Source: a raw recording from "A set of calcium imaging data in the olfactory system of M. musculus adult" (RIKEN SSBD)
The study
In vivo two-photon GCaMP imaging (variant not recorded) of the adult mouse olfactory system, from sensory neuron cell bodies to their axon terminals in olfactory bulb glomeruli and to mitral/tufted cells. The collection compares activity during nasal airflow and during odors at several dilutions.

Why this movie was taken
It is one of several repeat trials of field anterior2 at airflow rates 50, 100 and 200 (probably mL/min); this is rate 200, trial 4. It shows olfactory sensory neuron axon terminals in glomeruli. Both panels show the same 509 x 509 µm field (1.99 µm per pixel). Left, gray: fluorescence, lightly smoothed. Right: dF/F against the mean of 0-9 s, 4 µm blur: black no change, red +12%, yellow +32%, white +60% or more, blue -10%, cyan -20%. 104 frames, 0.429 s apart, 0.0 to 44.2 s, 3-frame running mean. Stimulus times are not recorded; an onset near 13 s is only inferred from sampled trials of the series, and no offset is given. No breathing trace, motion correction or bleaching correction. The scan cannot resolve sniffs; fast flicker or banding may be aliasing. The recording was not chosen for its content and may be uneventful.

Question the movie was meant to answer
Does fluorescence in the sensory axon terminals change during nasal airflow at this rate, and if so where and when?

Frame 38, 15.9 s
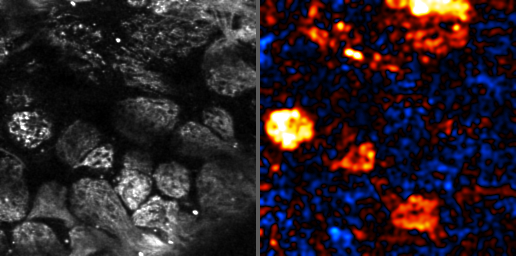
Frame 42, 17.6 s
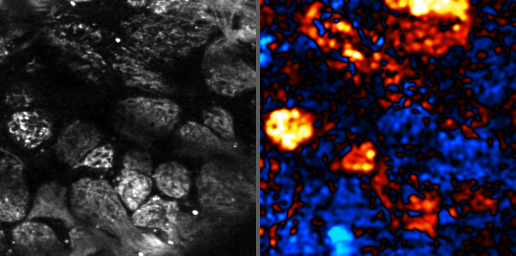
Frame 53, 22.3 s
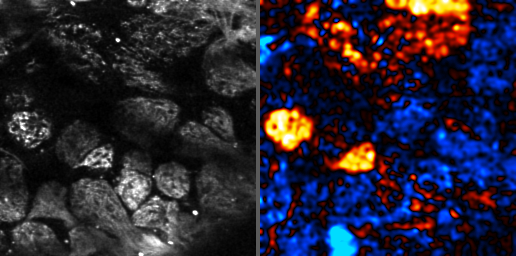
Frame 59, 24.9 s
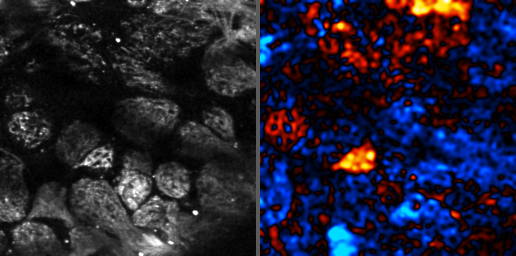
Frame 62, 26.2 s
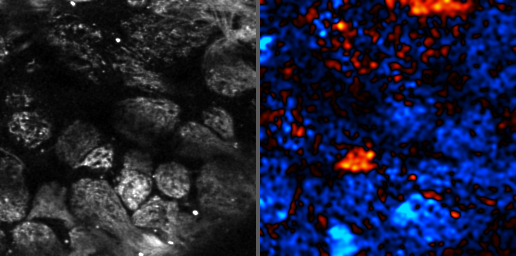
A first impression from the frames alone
One glomerulus loses sensory-terminal fluorescence about 2 s after its neighbours are excited, and recovers after their drive fades. Seen: a sharply bounded dip is small at 15.9 s, reaches about -20% and enlarges by 22.3 s, still holds at 24.9 s, eases from 26 s and is gone by about 33.9 s. Internal texture is kept while it dims, and the notes record the same delay and recovery in all five other trials examined. Established: sensory terminals carry ongoing airflow- and spontaneous-driven activity and receive GABA-B and D2-like presynaptic inhibition. Inference: the delay suggests a secondary effect, such as lateral inhibition recruited by active channels or a receptor whose basal firing is lowered by a component of the air stream. Recovery argues against bleaching. A tonic decrease in one receptor channel during airflow is less expected than a rise, and could carry sign information to mitral/tufted cells.

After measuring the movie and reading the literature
Airflow dims one smell-input glomerulus after a delay
In six of six recordings from one field of a mouse's smell centre, one cluster of smell-nerve endings dims by about a quarter, starting about two seconds after other clusters light up, but tissue movement on a similar delayed schedule means that reduced nerve activity is likely rather than proven.

Sensory neurons in the nose send axons to glomeruli, each collecting one receptor type. Nasal airflow excites some glomeruli. Here one glomerulus at the lower field edge does the opposite: its terminals dim while others brighten. No test that would prove a calcium fall (red reference, depth series, vessel label) or its cause (sham air, receptor block, cell-body imaging) could be run.

The dimming is real. In linearised fluorescence it is 31% in the main trial, not 20%; the colour scale had saturated. It appears in six of six trials at three airflow rates, by 19-31%, against about 2% in baseline comparisons over 360 boxes. It is late: half-depth at 16.65 s, against 14.13 s for half-rise of the excited glomerulus, and half-recovered near 26 s. A three-frame average cannot create such a lag. It is the strongest but not the only decrease: a left-edge glomerulus falls 16-25%, and a fifth of tissue boxes fall by more than 5%.

The chief doubt is movement. Tissue near the dip shifts by a fraction of a pixel with a similar delay, and this shift correlates with the dip at 0.79-0.94 in every trial. The sideways shift itself is far too small, since a full pixel changes the region by at most 2.3%, but it may accompany unmeasured movement in depth or blood-vessel dilation. Against that, displacement varies fivefold across trials and the dip less than twofold; equal displacements go with dips from -29% to a slight rise, and in the four rate-200 trials the dip comes first. In the other two, displacement comes first. The dip stops at the glomerulus border, and bright axon-rich pixels lose most. I put a calcium decrease at about 65% and depth movement or blood flow at about 30%.

If calcium falls, the mechanism is open. Ongoing sensory firing, some of it airflow-driven, is published. Either these neurons fire less, or bulb circuits restrain their terminals. Deeper dips accompany stronger excitation only after neighbour subtraction, and in three of six trials the excited glomerulus falls below half-peak by about 17 s while the dip lasts to about 26 s. The delay does not decide.

Inhibitory odour responses in mouse sensory neurons, including terminals, are known; the nearest paper I opened is PMC7335155. Only a late decrease during nominally odourless airflow would be new. The probable source paper was not openly available. I judge it a repeatable dimming in one field, probably a new case of a known kind.

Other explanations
1. Axial movement or tissue deformation, with or without functional blood-flow change: about 30%. For: a delayed displacement follows the dip's time course (r = 0.79-0.94); the area near the dip and the middle of the field move in opposite vertical directions, so it is not rigid, as local swelling could give, although intensity changes in excited glomeruli may bias the registration; 2 s lag and slow recovery suit blood flow; bright pixels dimming more is also what defocus does. Against: non-proportional (hysteresis), adjacent glomeruli flat, sharpness of the adjacent oval unchanged (0.317-0.340 before, 0.317-0.336 during), texture r = 0.88-0.97 versus 0.98 in baseline. Uniform vessel shading should dim all pixels by the same fraction and does not fit, but the display black level is unknown. 
2. Pure lateral motion: about 1%, too small by about tenfold. 
3. Bleaching: excluded by recovery and stable baseline. 
4. Feedback after a small unseen excitation: mean change at 14.2 s is +1.4%, one trial averages +6.7% at 13.7-15.0 s and the others -3.3 to +1.0%; not excluded, within 'other'. 
5. Display and averaging: gray linearised values and the coloured panel agree. A 3-frame running mean smears about 0.4 s each way and cannot make a 2 s lag or a 25% fall; single-plane data, no projection. About 1%. Detector offset not subtracted makes percentages underestimates if anything.

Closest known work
Nearest opened: PMC7335155 (passages): mouse sensory terminals in glomeruli, GCaMP3; says inhibitory responses were more easily detected in glomeruli than in cell bodies. Same: falls in sensory input. Differs: odours, not airflow; no delayed fall in the passages read. What would be left as new is only a late fall during nominally odourless airflow. 
PMC7873010 (opened, passages): review; reports inverse agonism lowering receptor basal activity in vivo, citing Inagaki et al. 2020 (Cell Rep, 'Widespread inhibition, antagonism, and synergy...'; not found in the open collection, not read), likely the closest primary result. 
PMC13116878 (opened, passages): glomerulus-specific basal activity driven partly by endogenous and airflow-evoked sensory firing; says this permits graded decreases ('Inhibited-glomeruli') and cites airflow responses in about 50% of glomeruli. Supplies the tonic activity needed, not this event. 
PMC6597857 (opened, passages): clean-air inhalation suppresses some tufted and mitral cells; output neurons, not sensory terminals. 
PMC9352350 (opened, passages): odour maps of sensory input; no decreases in the passages read. 
PMC5676773 (not opened, abstract opening only): odour-evoked inhibition of Drosophila sensory neurons by lowering constitutive receptor activity.

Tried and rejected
My first draft treated movement as excluded; checks showed a displacement on the dip's schedule, so that was withdrawn and the rival raised from about 5% to 30%. Net dip depth versus excitation (r = -0.91) as evidence for lateral inhibition: rejected, raw values and same-rate trials do not support it significantly. Texture correlation and the bright-pixel test as proof against defocus: suggestive only. Latency of the other dimming regions: too noisy (12.9-16.5 s). Pure lateral motion: rejected by simulated shifts. Ten searches for a delayed airflow-evoked fall in sensory terminals found none, in an open-access subset only.

